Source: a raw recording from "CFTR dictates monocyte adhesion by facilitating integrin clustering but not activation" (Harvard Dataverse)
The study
The authors ask how CFTR, the channel mutated in cystic fibrosis, affects monocyte adhesion and the integrins involved. Monocytes were recorded in a flow chamber on three experiment days, with or without the chemokine CCL2 and with 0, 10 or 50 µM CFTR inhibitor.

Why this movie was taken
It is one of many fields collected to compare these conditions. Here: 10 µM CFTR inhibitor (compound and timing not recorded), no CCL2 (inferred from the folder label), 14 September 2022. The paper describes a coating of P-selectin and ICAM-1. The monocytes' source is not recorded for this assay; other folders use human blood monocytes. 'Adherence' names the assay, not each cell's behaviour. Single greyscale panel, transmitted light with DIC-like relief; no fluorescence, and integrins are not labelled. Dark bands at top and bottom appear to be channel walls. Flow runs right to left (inferred). 512 x 512 px, about 0.97 µm per pixel (inferred); 30 raw frames 0.1 s apart, 0 to 2.9 s (rate inferred), without registration or shading correction. Shear stress and time since flow began are unknown; cell density differs between fields. No addition during the movie is recorded.

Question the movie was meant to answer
How do monocytes behave on the coated surface under flow with this inhibitor dose and no CCL2?

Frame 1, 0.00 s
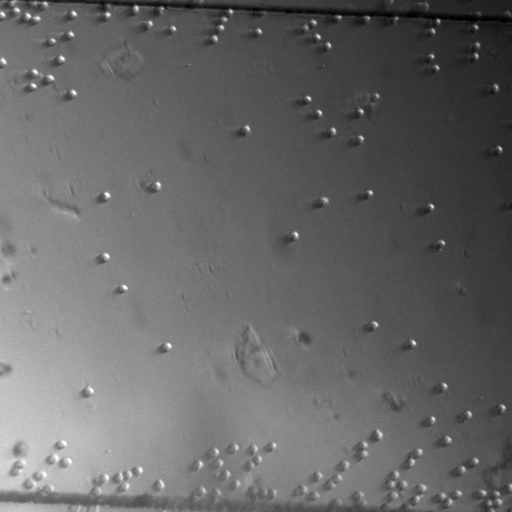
These are monocytes in a flow chamber coated with P-selectin and ICAM-1, which stand in for inflamed vessel wall. In other work, monocyte PSGL-1 forms short-lived bonds with P-selectin that let cells tether and roll against the drag. ICAM-1 holds them firmly only when β2 integrins such as LFA-1 switch from bent, low-affinity forms to extended, high-affinity ones. CCL2, acting through CCR2, normally helps trigger that switch, but it is absent here. The experiment therefore asks whether monocytes given 10 µM CFTR inhibitor roll, arrest or let go without that chemokine signal; one field cannot separate a drug effect from baseline.

At this moment roughly a hundred or more monocytes lie near the coated surface, compact and round at about 10 µm across, with no evident spreading or polarisation. Their sharp, unstreaked outlines suggest they are slow or stationary during the exposure, though a single frame cannot distinguish rolling from arrest. They are crowded along both side walls and sparse in mid-channel. Shear is typically lower near side walls, so bonds there would probably survive longer, but uneven delivery or settling of cells could give the same pattern. Integrin state is not visible; displacement over the next seconds will be the evidence.

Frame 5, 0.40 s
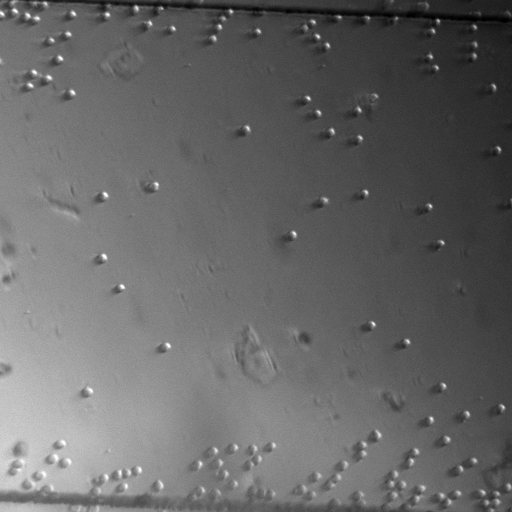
The monocytes are now separating into slow rollers and cells that barely move, so the earlier reading of slow or stationary cells holds. Against fixed marks on the surface, many creep in the inferred flow direction. The fastest in mid-channel cover about 4-6 µm in 0.4 s, roughly 10-15 µm/s and under one cell diameter, while others nearby stay within about 1 µm of where they were. Many cells along the side walls also shift only slightly.

Freely carried cells would usually travel much faster, although shear is unknown here. The creep therefore probably reflects P-selectin bonds with PSGL-1 breaking at the rear as new ones form in front. The near-stationary cells may have additional β2 integrin bonds to ICAM-1, or simply be pausing on more selectin bonds; 0.4 s cannot separate these. No cell visibly lets go into the stream, and all remain round. Neighbours under similar flow differ, so bond number or integrin state probably varies between cells even without CCL2.

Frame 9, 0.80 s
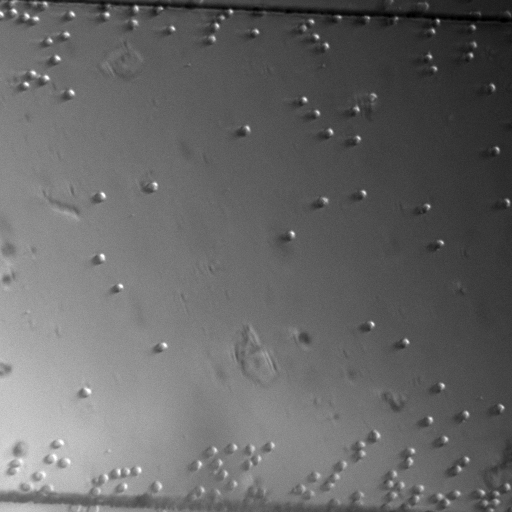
The monocytes are still rolling in a jerky, cell-by-cell way, as expected if a few short-lived bonds carry the load. Along one side wall, a monocyte skipped about 14 µm downstream, most of it between 0.60 and 0.70 s, then slowed again, while close neighbours hardly moved. Near the opposite wall, another advanced about 7 µm. Low wall shear therefore does not hold every cell there, although crowding and collisions could also matter.

In mid-channel, the moving cells mostly covered about 1-3 µm in 0.4 s, and several others stayed within about 1 µm. The skip probably reflects PSGL-1 bonds to P-selectin failing together, with new ones catching the cell shortly after. Its recapture fits a tethered roller better than a freely carried cell.

The steadiest monocytes have now held for the whole 0.8 s, which makes β2 integrin–ICAM-1 support more plausible but still unproven. They remain round, with no sign of spreading.

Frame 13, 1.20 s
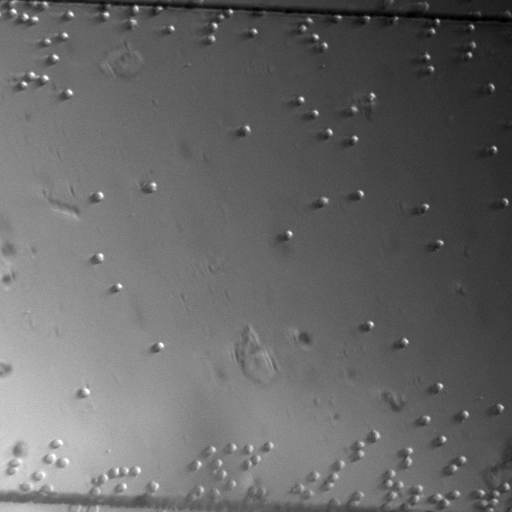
The monocytes continue slow, adhesive rolling without the large skip seen in the previous interval, so bond breakage and replacement appear to stay roughly in step. The fastest cells, near one side wall, advance about 3-4 µm in 0.4 s (roughly 10 µm/s), and many others creep 1-3 µm. None visibly detaches into the stream.

In mid-channel, a monocyte holds within about 1 µm while the cell beside it, a few diameters away, moves nearly 3 µm downstream. Shear should be similar for such close neighbours, so the difference probably lies in the cells or the coating beneath them: PSGL-1 and P-selectin density, or how many β2 integrins can bind ICAM-1. Some basal integrin activity without CCL2 could explain the holders, but a longer-lived selectin cluster or a sticky patch would look the same over 0.4 s.

All cells remain round, so there is still no sign of the spreading that can follow firm arrest.

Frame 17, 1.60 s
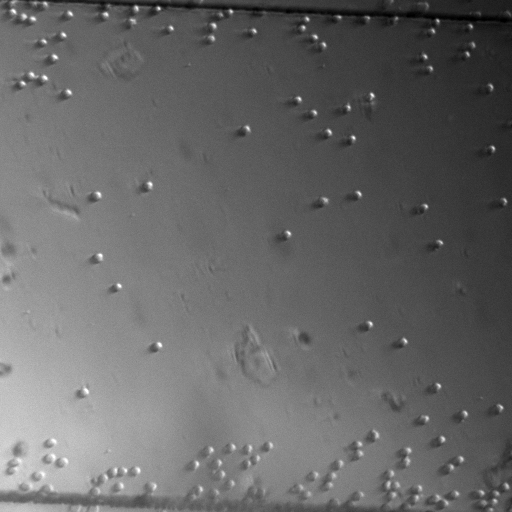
The monocytes keep rolling in small steps, and two again move faster than their neighbours before slowing. In the mid-channel cluster, one advances about 6 µm, roughly half of it in the first 0.1 s, then slows to about 1 µm or less per 0.1 s. Near a side wall, another also covers about 6 µm, some 4 µm of it between 1.40 and 1.50 s. This fits a brief loss of PSGL-1–P-selectin bonds followed by renewed braking, although uneven coating or local flow could contribute.

Most other movers creep only about 0.5-2.5 µm. Two mid-channel monocytes show no measurable displacement at all, and several more stay under 1 µm. One of the two holders lies only a few diameters from a cell that creeps about 2 µm, so the contrast between neighbours persists. β2 integrin–ICAM-1 bonds may help the holders even without CCL2, but durable selectin bonds remain an alternative. No cell visibly detaches, and none spreads, so adhesion persists without visible progression beyond rolling and holding.

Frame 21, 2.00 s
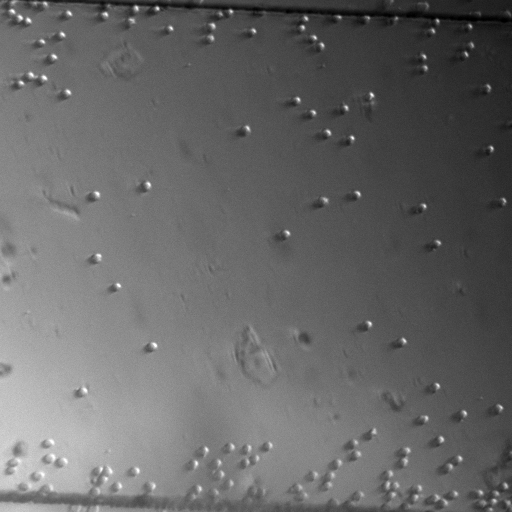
The monocytes are still rolling unevenly, and two of them slip downstream together before being caught again. These adjoining cells, near one side wall, cover roughly 13 µm, mostly between 1.60 and 1.80 s, then nearly stop beside other monocytes, while the cell just upstream of them hardly moves. The joint start suggests that they were touching and that drag on one broke the other's bonds too. Their recapture probably involved new PSGL-1–P-selectin bonds, but collision with the cells ahead may have helped stop them, so this slip is weaker evidence for bond-based braking than the earlier single-cell skips.

In mid-channel, one monocyte rolls about 5 µm in fairly even steps, as expected when bond formation keeps pace with rupture. Two nearby cells move only about 1 µm or less, and others elsewhere show no measurable displacement. Stable adhesion, whether by β2 integrins or clustered selectin bonds, therefore remains possible without CCL2. No cell visibly detaches or spreads.

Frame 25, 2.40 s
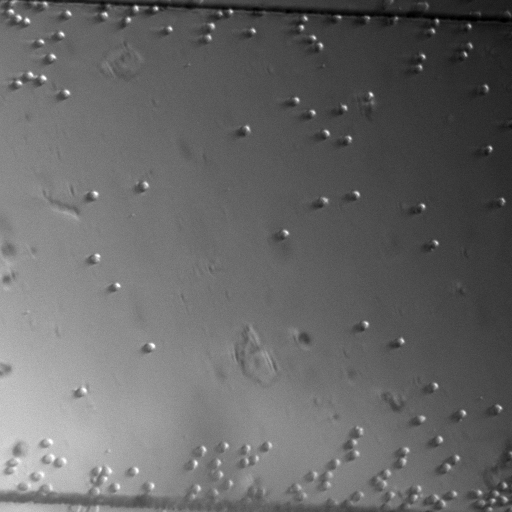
The monocytes keep rolling and holding, and near one side wall two slips interrupt the creep. At 2.00 s one monocyte, unlike the rounder cells around it, appears drawn out along the flow, with a narrow end upstream. It moves less than 2 µm by 2.10 s, then jumps about 8-9 µm in 0.1 s, looks more compact and slows beside another monocyte, covering about 13 µm in all. Drag may have stretched it against a rear PSGL-1–P-selectin attachment that then failed. Its upstream face still carries small knobs after the jump, however, so an irregular cell, or one carrying a fragment, turning over as it rolls is just as plausible.

Closer to the same wall, two touching monocytes both shift about 10 µm between 2.30 and 2.40 s, ending beside a third. As in the earlier paired slip, drag on one probably helped break the other's bonds, and the cell ahead may have helped stop them.

Elsewhere, a few near-wall cells advance about 4-6 µm, and most others creep about 0.5-2.5 µm. Two mid-channel monocytes show no measurable movement. The holders' β2 integrin contribution remains unresolved, and no cell visibly spreads or leaves in the stream.

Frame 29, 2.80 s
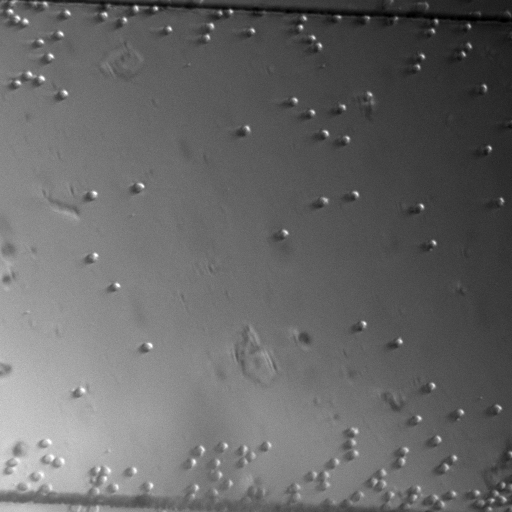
The monocytes remain on the surface in a mix of rolling and holding, with no shift toward firm arrest or wholesale release. In mid-channel, one advances about 5 µm, over half of it by 2.50 s, then nearly stops with no cell ahead to block it. Renewed PSGL-1–P-selectin braking therefore fits better than collision, although a stickier patch of coating could also slow it.

Near a side wall, the monocyte that had been drawn out moves again. Now the upstream member of a row of three, it advances about 5 µm, mostly between 2.50 and 2.70 s, while the other two move only about 1 µm. Its earlier recapture was therefore only a brief brake, and contact with neighbours did not hold it. The knobs on its upstream face change arrangement as it moves, which favours an irregular cell turning over as it rolls.

Most other movers creep about 0.5-2.5 µm. Several mid-channel monocytes stay within about 1 µm, including some a few diameters from creeping cells. Such holding without CCL2 allows for basal β2 integrin–ICAM-1 binding but cannot prove it. None visibly spreads, and an inhibitor effect would require matched untreated fields.

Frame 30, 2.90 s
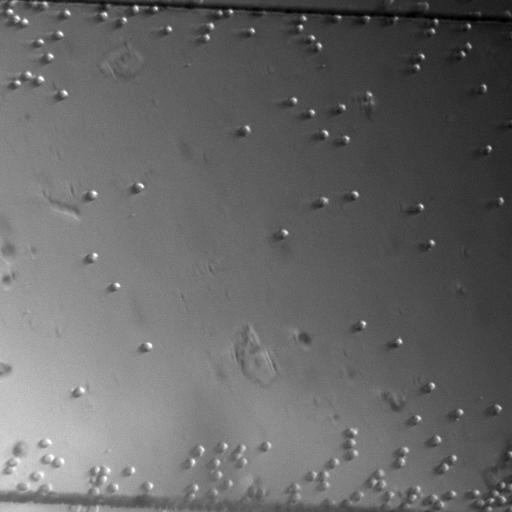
In this last 0.1 s the monocytes are mostly held or creeping by less than about 1 µm, but one near a side wall appears to slip abruptly. In a close group of three, the cell lying just upstream of the other two is next seen on their downstream side, about 12-14 µm further on. That is over 100 µm/s, some 40 times the typical creep of about 3 µm/s, so its PSGL-1–P-selectin bonds probably gave way together. It may have climbed over or squeezed between its neighbours; because the cells touch, two of them trading places by collision is also possible, and each would then have moved only about 6-7 µm. The movie ends before any recapture could be seen.

Across 2.9 s, then, these monocytes show slow rolling, brief slips and short-term holding without CCL2, with no visible spreading. Selectin bonds could account for most of this; basal β2 integrin–ICAM-1 binding remains possible for the holders. Any inhibitor effect still needs matched fields and longer tracking.

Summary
Monocytes on P-selectin and ICAM-1 resist flow with two bond types. In other work, PSGL-1–P-selectin bonds break and re-form to allow rolling, while activated β2 integrins binding ICAM-1 give firm arrest. The inhibitor is present and CCL2 absent.

From 0 to 2.9 s, most monocytes here crept downstream, typically at about 3 µm/s. The fastest mid-channel cells covered about 17-19 µm overall, averaging near 6 µm/s, so the early 10-15 µm/s estimates captured short bursts. Two mid-channel cells did not measurably move, nor did several against a side wall. Abrupt slips of about 8-14 µm interrupted the rolling: one cell at 0.60-0.70 s, a touching pair at 1.70-1.80 s, a drawn-out cell at 2.10-2.20 s, a second touching pair at 2.30-2.40 s, and probably one cell at 2.80-2.90 s. The first four slowed again, probably on new selectin bonds, though neighbours may have stopped all but the first. No cell visibly spread or left in the stream.

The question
The movie answers partly. In this field, with 10 µM inhibitor and no CCL2, monocytes mainly roll slowly and unevenly, with a minority holding still. Comparing 0.00, 0.80, 1.60, 2.40 and 2.90 s shows both behaviours, including neighbours that differ. Another recording from the same condition (field 4) shows the same place on the surface, with cells at the same two mid-channel spots and again not moving. If these are the same cells, they held across recordings, though the time between is unknown. Unlabelled integrins leave the cause open. The movie cannot say whether the inhibitor raised, lowered or left adhesion unchanged. Same-day fields without CCL2 also show slow rolling at about 2 µm/s, both untreated and at 50 µM. They are far more crowded, and this field differs as much from field 4 (about 2.3 µm/s) as from them, so no dose effect can be read. That needs known shear, matched density and replication across days.

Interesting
1. The clear slips over about 8 µm occurred near side walls, where lower shear should favour holding. Crowding is the likelier reason: in untreated same-day fields that are also crowded in mid-channel, touching cells slip there too, by about 8-16 µm in 0.1 s. Moderate confidence. Test: track slips per cell against wall distance and neighbour contact, at several densities.

2. Holding and rolling neighbours stayed distinct for 2.9 s (for example the mid-channel holders at 0.00 and 2.90 s). Some monocytes may have basally active β2 integrins, or sit on sticky coating; dead or damaged cells could also stick. In neutrophils, P-selectin binding alone can extend nearby β2 integrins within a second (PMC9692129), so CCL2 may not be required. The difference is clear; its cause is uncertain. Test: block β2 integrins, omit ICAM-1, and image both extended LFA-1 and its clustering, since clustering rather than activation is reported defective in cystic fibrosis monocytes (PMC13685610).

3. A drawn-out monocyte jumped after 2.10 s. In neutrophils rolling on P-selectin, breaking one membrane tether gives a forward microjump (PMC4928115), which would fit. Its upstream face stayed knobbly and changed arrangement afterwards, so an irregular cell or one carrying a fragment, turning over, is at least as likely. Low confidence, one event. Test: fast membrane-dye imaging near the surface, with PSGL-1 blocked.

